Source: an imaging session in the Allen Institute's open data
# Inhibitory neurons in visual cortex report a change that the mouse ignores

A mouse learning to lick for water whenever one photograph replaced another had a curious gap in its skill. For half an hour it caught 103 of 110 changes to seven of the pictures, but only 1 of 13 changes to the eighth. Then it stopped reporting changes to any of them. The inhibitory neurons of its primary visual cortex shared neither failure. They answered the ignored picture as strongly as the others, and they went on marking changes after the mouse had stopped working.

What moved these cells most was whether the mouse was running. They also differed by depth. Cells near the surface held a longer trace of the last picture, probably as lingering calcium, and they reached their highest activity of the hour when the pictures ended.

## The circuit and the experiment

Inhibitory neurons control when, and how strongly, the excitatory cells of the cortex respond. From other work, parvalbumin cells inhibit cell bodies, somatostatin cells inhibit dendrites, and VIP cells mainly inhibit other inhibitory cells. Neurogliaform cells and their relatives supply slow inhibition near the surface. In this mouse all of these classes could carry the calcium indicator jGCaMP8s, so any assignment of a cell to a class below is a guess.

The recording covers 563 cell bodies at eight depths, from 38 to 302 µm, in a patch 400 µm wide. That spans roughly layer 1 and layer 2/3. Each depth was imaged about 11 times a second. Activity is given as ΔF/F, the percentage by which a cell's fluorescence exceeds its baseline. Here "shallow" means the 192 cells at 38–116 µm and "deep" the 280 cells at 196–302 µm. Cells lying directly above one another did not behave like duplicates.

The mouse, a four-month-old female, was at the first training stage that uses natural pictures. She was head-fixed on a running disc. A picture flashed for 250 ms every 750 ms, with grey in between, and repeated until another of the eight took its place. A prompt lick after a change earned 10 µL of water, and a premature lick postponed the change. Her median reaction time was 0.41 s, and she also licked at about 9% of repeats.

While the mouse ran, a repeated flash excited 472 cells (84%) and suppressed 18. The average response was 3.7% ΔF/F and was half complete about 60 ms after the picture appeared. Some of that signal may come from surrounding axons and dendrites. With their glow subtracted in full, a deliberately harsh step, the response halved and 332 cells remained excited.

## 1. The ignored picture drives a full-sized change signal

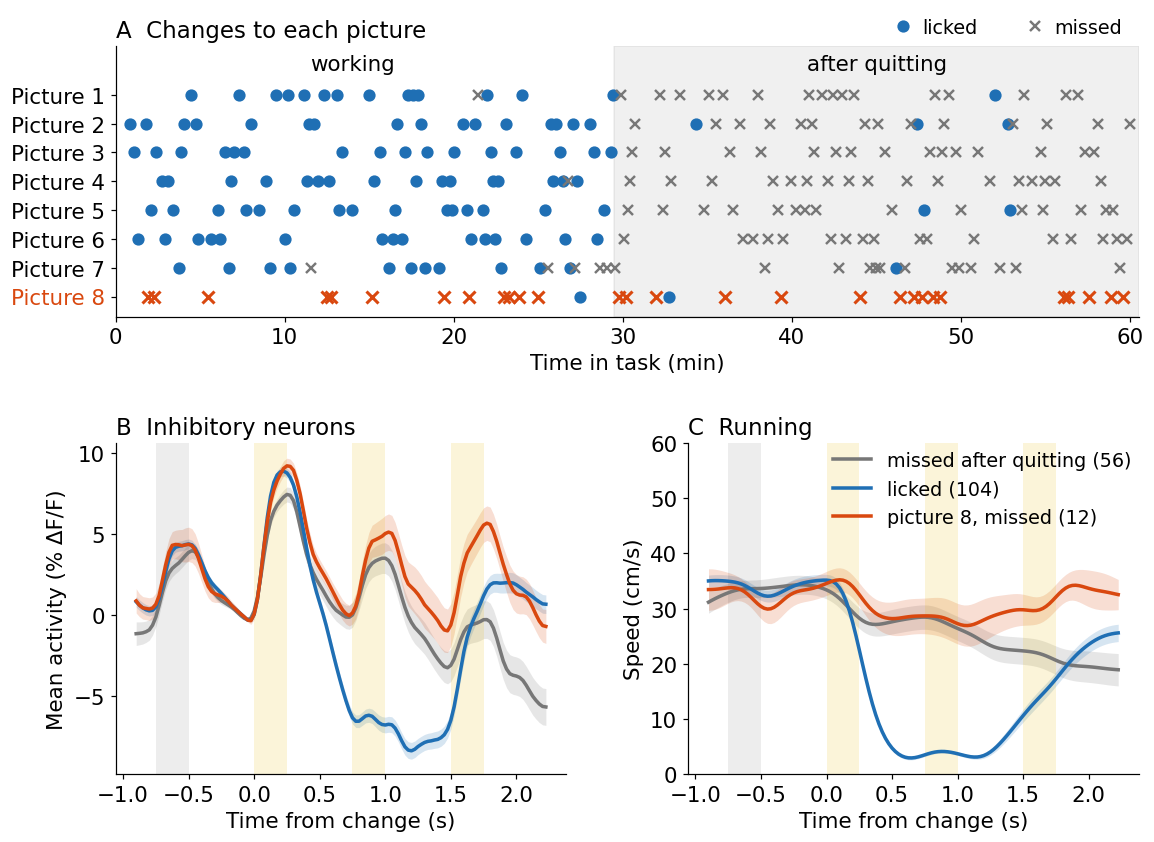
*A: every scored change, with pictures numbered for this account. B: mean activity, relative to its level just before the change. C: running speed. Shading around the curves shows standard errors. Grey bars mark the old picture and yellow bars the new one. In B and C, the misses after quitting are those on which the mouse was already running.*

The failure had a direction. The mouse almost never reported the arrival of picture 8, yet she reported its replacement 14 times out of 14. The misses were scattered among successful trials, and she was running at her usual 35 cm/s when they came.

The inhibitory population responded with 7.8% ΔF/F to the 12 ignored arrivals and 7.9% to the 104 changes that earned water. The difference is uncertain by about one percentage point. Both values come from the first quarter second, before the typical lick, and both are about twice the response to the preceding flash.

The signal was also there on single trials. A readout of the population, trained on other trials and set to mistake 5% of repeats for changes, flagged 11 of the 12 ignored changes and 95 of the 104 reported ones. A readout that had never met picture 8 still ranked its changes above its repeats 97% of the time.

The readout's margin was smaller for picture 8 than for most pictures, but a weak signal does not easily explain the failure. Picture 1 gave the weakest change signal of all, and the mouse caught it 14 times out of 15. The seven misses of other pictures had somewhat weaker responses (6.2% ΔF/F). They say little about ordinary lapses, because five were of picture 7 and most came in the last minutes before she quit.

Her legs offer a clue. While working, she braked briefly at repeated flashes, by 4.8 cm/s on average, even when she did not lick. For repeats of picture 8 the braking was 0.1 cm/s, as if that picture were no occasion to act. The clue is imperfect, because one well-detected picture also drew little braking. And the ignored arrivals of picture 8 did slow her, by about 6 cm/s, so the change may have registered without releasing a lick.

Mice in this task are known to find some changes easier in one direction than the other (Hu et al., 2021, PLoS Computational Biology). Here the asymmetry was nearly absolute, and the size of the inhibitory response did not account for it. My guess is that the mouse had learned to act on a feature that picture 8 lacks, or on a part of the screen that these cells do not see.

## 2. The change signal lasts one flash and outlasts the will to work

Changes evoked a larger response than repeats of the same picture in 351 cells (62%) and a smaller one in 16. The population response roughly doubled at every depth, by factors of 1.9 to 2.5.

One exposure used up the whole advantage. In the second half of the session, when drinking rarely interrupted the sequence, the running mouse's cells gave 7.0% ΔF/F to the first flash of a picture, 3.4% to the second and 3.7% to the tenth. Longer history added a little. Across the session, changes during running evoked 6.7% ΔF/F after 10 or 11 showings of the old picture and 8.2% after more than 20. The response did not depend on whether the previous change had been rewarded.

The mouse quit abruptly at 29.5 minutes, after about 1.1 mL of water. She caught only 8 of the remaining 131 changes, no better than her rate of licking at repeats. She still licked in about as many bouts as before, but no longer in time with the flashes, and she left most of ten free drops waiting for 10 s or more. Her braking had been fading long before: for the seven other pictures it was 7.4, 4.2 and 2.4 cm/s in the first three ten-minute periods, and near zero afterwards.

The cells changed much less. Missed changes during running still evoked 6.4% ΔF/F, about a fifth below the earlier value. Responses to repeats fell by about a tenth, so a change still nearly doubled the response. Cells also largely kept their picture preferences, with a median correlation of 0.78 between the two halves.

Steady activity at matched running speed rose after she quit, from 14% to 20% ΔF/F. This cannot safely be read as a signal of disengagement. A background glow appeared over the same minutes, even in the darkest tissue, and only about a third of the rise remains when the surrounding glow is fully subtracted.

The likely source of the change signal is adaptation. A new picture recruits rested inputs, which weaken after one use. Hu and colleagues found that a model with depressing synapses reproduces such responses in excitatory cells during this task, and inhibitory cells could inherit them. That mechanism needs no motivation, which fits a signal that survives quitting.

## 3. Running lifts almost every cell, starting before the first stride

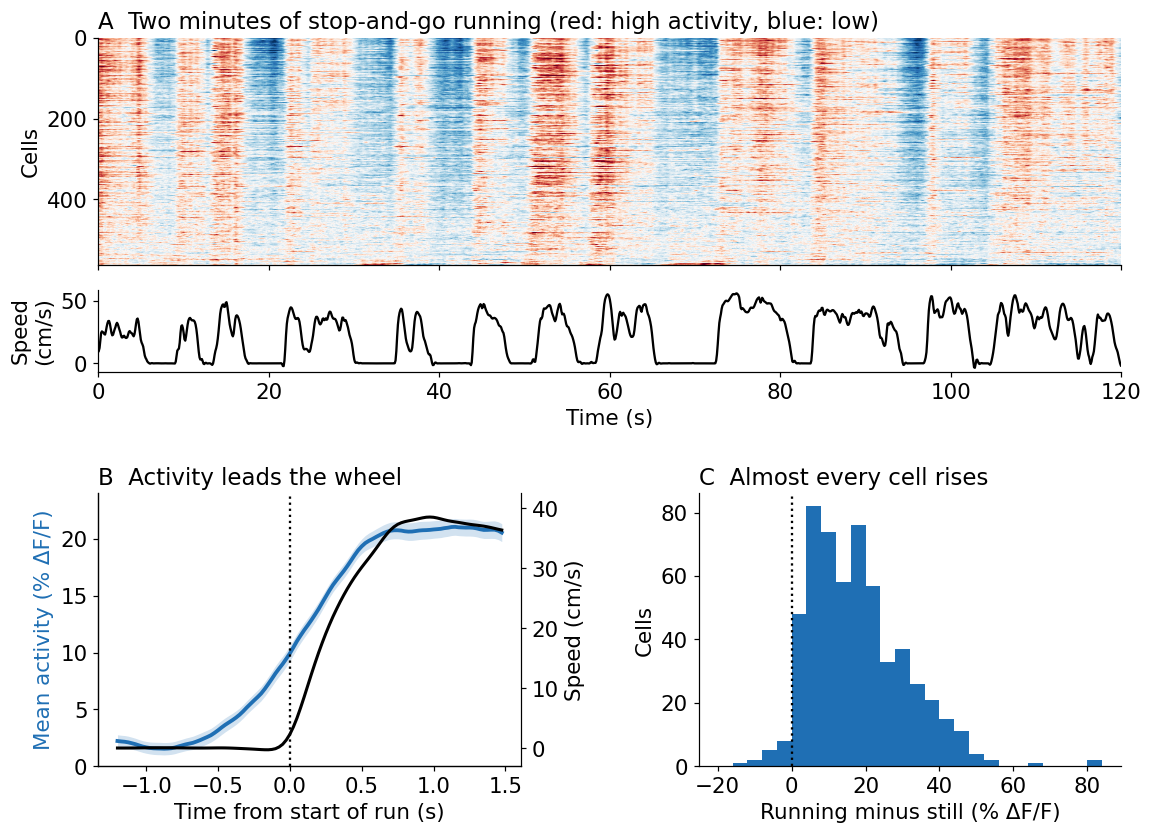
*A: all cells during two minutes after quitting, sorted by the effect of running. B: the average of 78 starts from rest. C: the effect of running on each cell.*

After quitting, the mouse fell into stop-and-go running, which exposed the effect of movement apart from licking. Running raised activity in 521 cells (93%) and lowered it in 7. The population mean went from 2.6% to 20% ΔF/F, a shift more than twice the size of the response to a picture change. Each cell's effect was stable, with a correlation of 0.95 between the last two quarters of the session. With the surrounding glow fully subtracted, 485 cells still rose and 25 fell.

Most of the effect came from moving at all. Activity was already 17% ΔF/F at 5–15 cm/s and reached only 23% at 45–55 cm/s. Running also enlarged the response to a repeated flash, from 1.4% to 3.6% ΔF/F.

The cells began to rise about half a second before the disc turned forward and had completed roughly 40% of their climb by then. In 348 cells the rise was evident 150–300 ms before the start. Tiny movements of the disc appeared about 300 ms ahead, so postural preparation may contribute. Still, the early onset and the near absence of dimming cells argue against the brain simply shifting out of focus.

Running is known to recruit VIP, somatostatin and parvalbumin cells together during visual stimulation (Pakan et al., 2016, eLife). Other inhibitory subtypes prefer rest (Bugeon et al., 2022, Nature), and such cells were strikingly scarce here. The probable cause of the rise is a broadcast signal that accompanies the decision to move, such as acetylcholine or input from motor areas, reinforced by local excitation. Without a pupil measurement, movement and arousal cannot be separated.

## 4. Inhibitory activity collapses while the mouse drinks

Successful and ignored changes parted company only after the first response, as the first figure shows. On successful trials the mouse braked from 35 to 5 cm/s within half a second. About a second after the change, 502 cells (89%) had fallen below their earlier level, and the population mean had dropped from 14% to 3% ΔF/F. The next flash barely interrupted the fall. Activity recovered as she set off again. Missed changes in the working period produced no drop.

This looks like a reward signal, but stopping can explain most of it. Spontaneous stops without licking produced a drop of 10.0 points, against 10.7 after reward, although they came mostly after she quit and began from a higher level. The cells most excited by running fell furthest during drinking (rank correlation 0.66). Only 19 cells rose, and most of those followed the flashes of the new picture.

The probable mechanism is withdrawal of the running drive. Whatever its cause, the cortex receives its reward during a brief trough in inhibitory activity. Whether that trough helps learning is an open question, since excitation may fall at the same time.

## 5. Each picture leaves a calcium trace that is longer near the surface

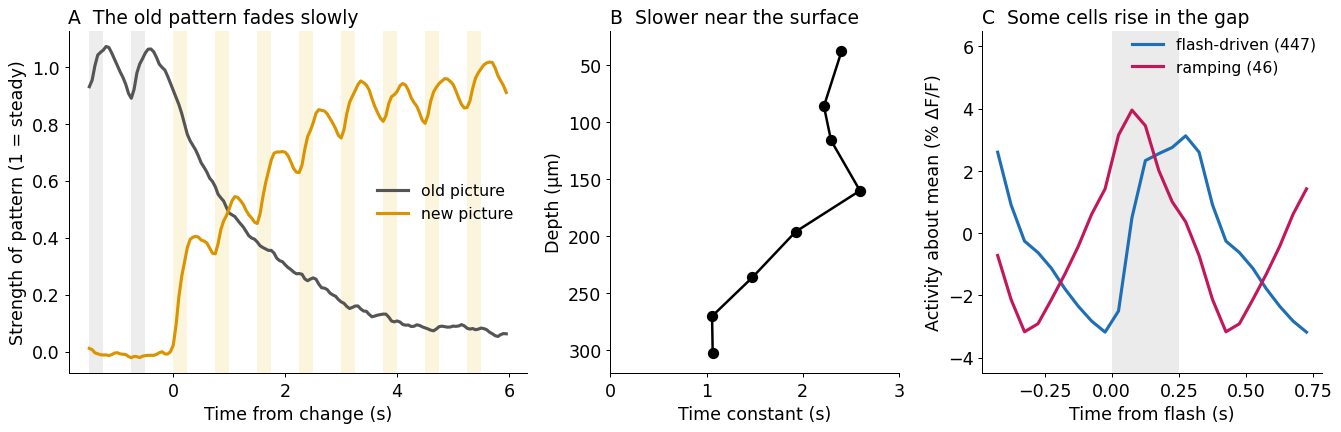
*A: the strength of the activity patterns belonging to the old and new pictures. B: how slowly the old pattern fades at each depth. C: timing within the flash cycle during running, for ramping cells and the remaining flash-driven cells.*

Inhibitory neurons are often described as poorly selective. Here the activity of 536 cells (95%) depended on which picture was being repeated, even at the end of the grey gap. In a typical cell the most and least effective pictures differed by 17% ΔF/F, as much as the effect of running. The population identified the picture from a single gap 98% of the time, on trials not used for training.

These patterns changed over slowly. The new one took about four flashes to reach three quarters of its steady strength, and it overtook the old one only after about a second. The old pattern faded with a time constant of 1.9 s. The previous picture could still be named on 68% of trials after 3 s and 41% after 6 s, where chance is 14%. The picture yet to come could not be named (10–15%), so slow drift does not explain this.

The time constant was 2.3 s in shallow cells and 1.4 s in deep cells, falling to 1.1 s at the two greatest depths. The difference survived full subtraction of the surrounding glow.

It is tempting to call this the memory the task requires, but lingering calcium is the more probable explanation. The old pattern faded no faster when the population collapsed during drinking (2.1 s, against 1.7 s after misses), whereas the growth of the new pattern stalled. A trace held by continued firing should have suffered too. On the other side, the same cells followed running faster than they followed pictures, with median time constants of about 0.65 and 1.6 s. A single fixed calcium decay therefore does not fit everything. The depth gradient probably reflects different cell classes, which may differ in calcium handling, in firing, or in both.

## 6. A small group climbs through the grey gap

Most cells peaked as the picture ended and then declined. Only 16 (3%) were still rising a tenth of a second after it disappeared, so responses to picture offset were uncommon.

Another pattern appeared clearly in 46 cells (8%). They reached their minimum about 175 ms after the picture vanished and climbed through the rest of the gap. They peaked about 75 ms into the next flash and then fell while the picture was still on. They made up 15% of shallow cells and 6% of deep cells. Running raised their activity more than that of other cells, by 30% against 17% ΔF/F.

The ramp was not a by-product of rhythmic braking. It was at least as large after the mouse quit as before (3.1% and 2.9% ΔF/F), and it persisted for picture 8. Of 35 ramping cells identified from the first half alone, 33 still climbed in the second. The ramp did shrink to 0.9% when she stood still.

In well-trained mice, VIP cells ramp between familiar pictures and are suppressed by their onset (Garrett et al., 2020, eLife). These cells are plausibly VIP cells, in which case the pattern already exists at the first stage of training with natural pictures, though how many days she had spent on them is unknown. Its survival after quitting argues against expectation of reward. It could be simple recovery from the inhibition that each flash evokes.

## 7. Shallow cells surge when the pictures end

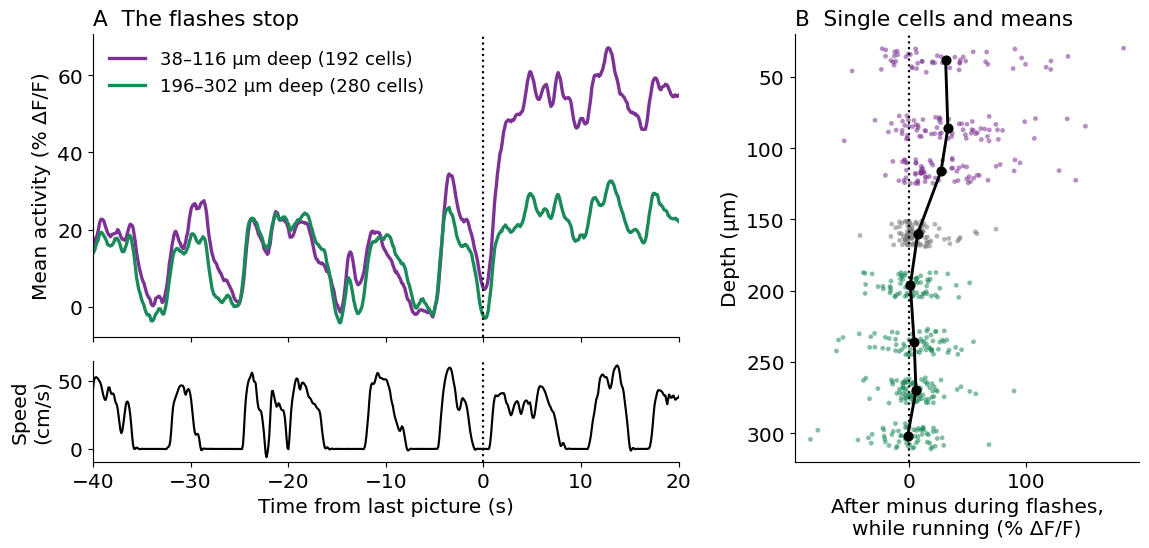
*A: shallow and deep cells around the final flash. B: each cell's activity while running after the task, relative to running during the second half of the task.*

Recording continued for 20 s after the last picture. Within about two seconds, shallow and deep cells, which had been rising and falling together, separated. During running, shallow cells averaged 56% ΔF/F, against their usual 26%. Deep cells hardly changed, at 25% against 22%.

The shallow mean exceeded that of all 92 equally long stretches of the second half that contained enough running for comparison. One came close, at 49%, when the mouse set off after a long halt with the pictures still flashing, but that episode lifted deep cells too, to 32%. After the last picture, 56 shallow cells (29%) beat their own record for these stretches, as did 21 deep cells (8%). The surge survived full subtraction of the surrounding glow. It also persisted through the mouse's brief halts, when shallow cells stayed at 48% ΔF/F, compared with 6% during halts in the task.

One reading is release from inhibition. The flashes may drive somatostatin cells that hold down VIP and layer 1 cells, and VIP cells are known to favour weak stimulation (Millman et al., 2020, eLife). In keeping with this, shallow ramping cells rose more than their neighbours, by about 47 against 28 points, although they supplied only about a fifth of the surge. But the absence of pictures was not enough by itself. Before the task began, the mouse ran fast with no pictures, and shallow cells were less active than during the first minutes of flashes.

My guess is that the end of an hour-long rhythm acts as an arousing surprise, carried by long-range or neuromodulatory inputs to the top of the cortex. It happened once, and an unrecorded change in the screen's brightness or an event in the room could have contributed.

## What this suggests about the circuit

In this one mouse, inhibitory activity in upper visual cortex had three main parts. Movement set the level for nearly every cell. The current picture set a pattern across cells, whose calcium trace lingered longest near the surface. A new picture added a brief burst, whether or not the mouse acted on it. Her two large failures, ignoring one picture and abandoning the task, left that burst largely intact. The excitatory cells that carry the signal onward were not recorded, but the main limit on her performance probably lay in how the rest of the brain used it.

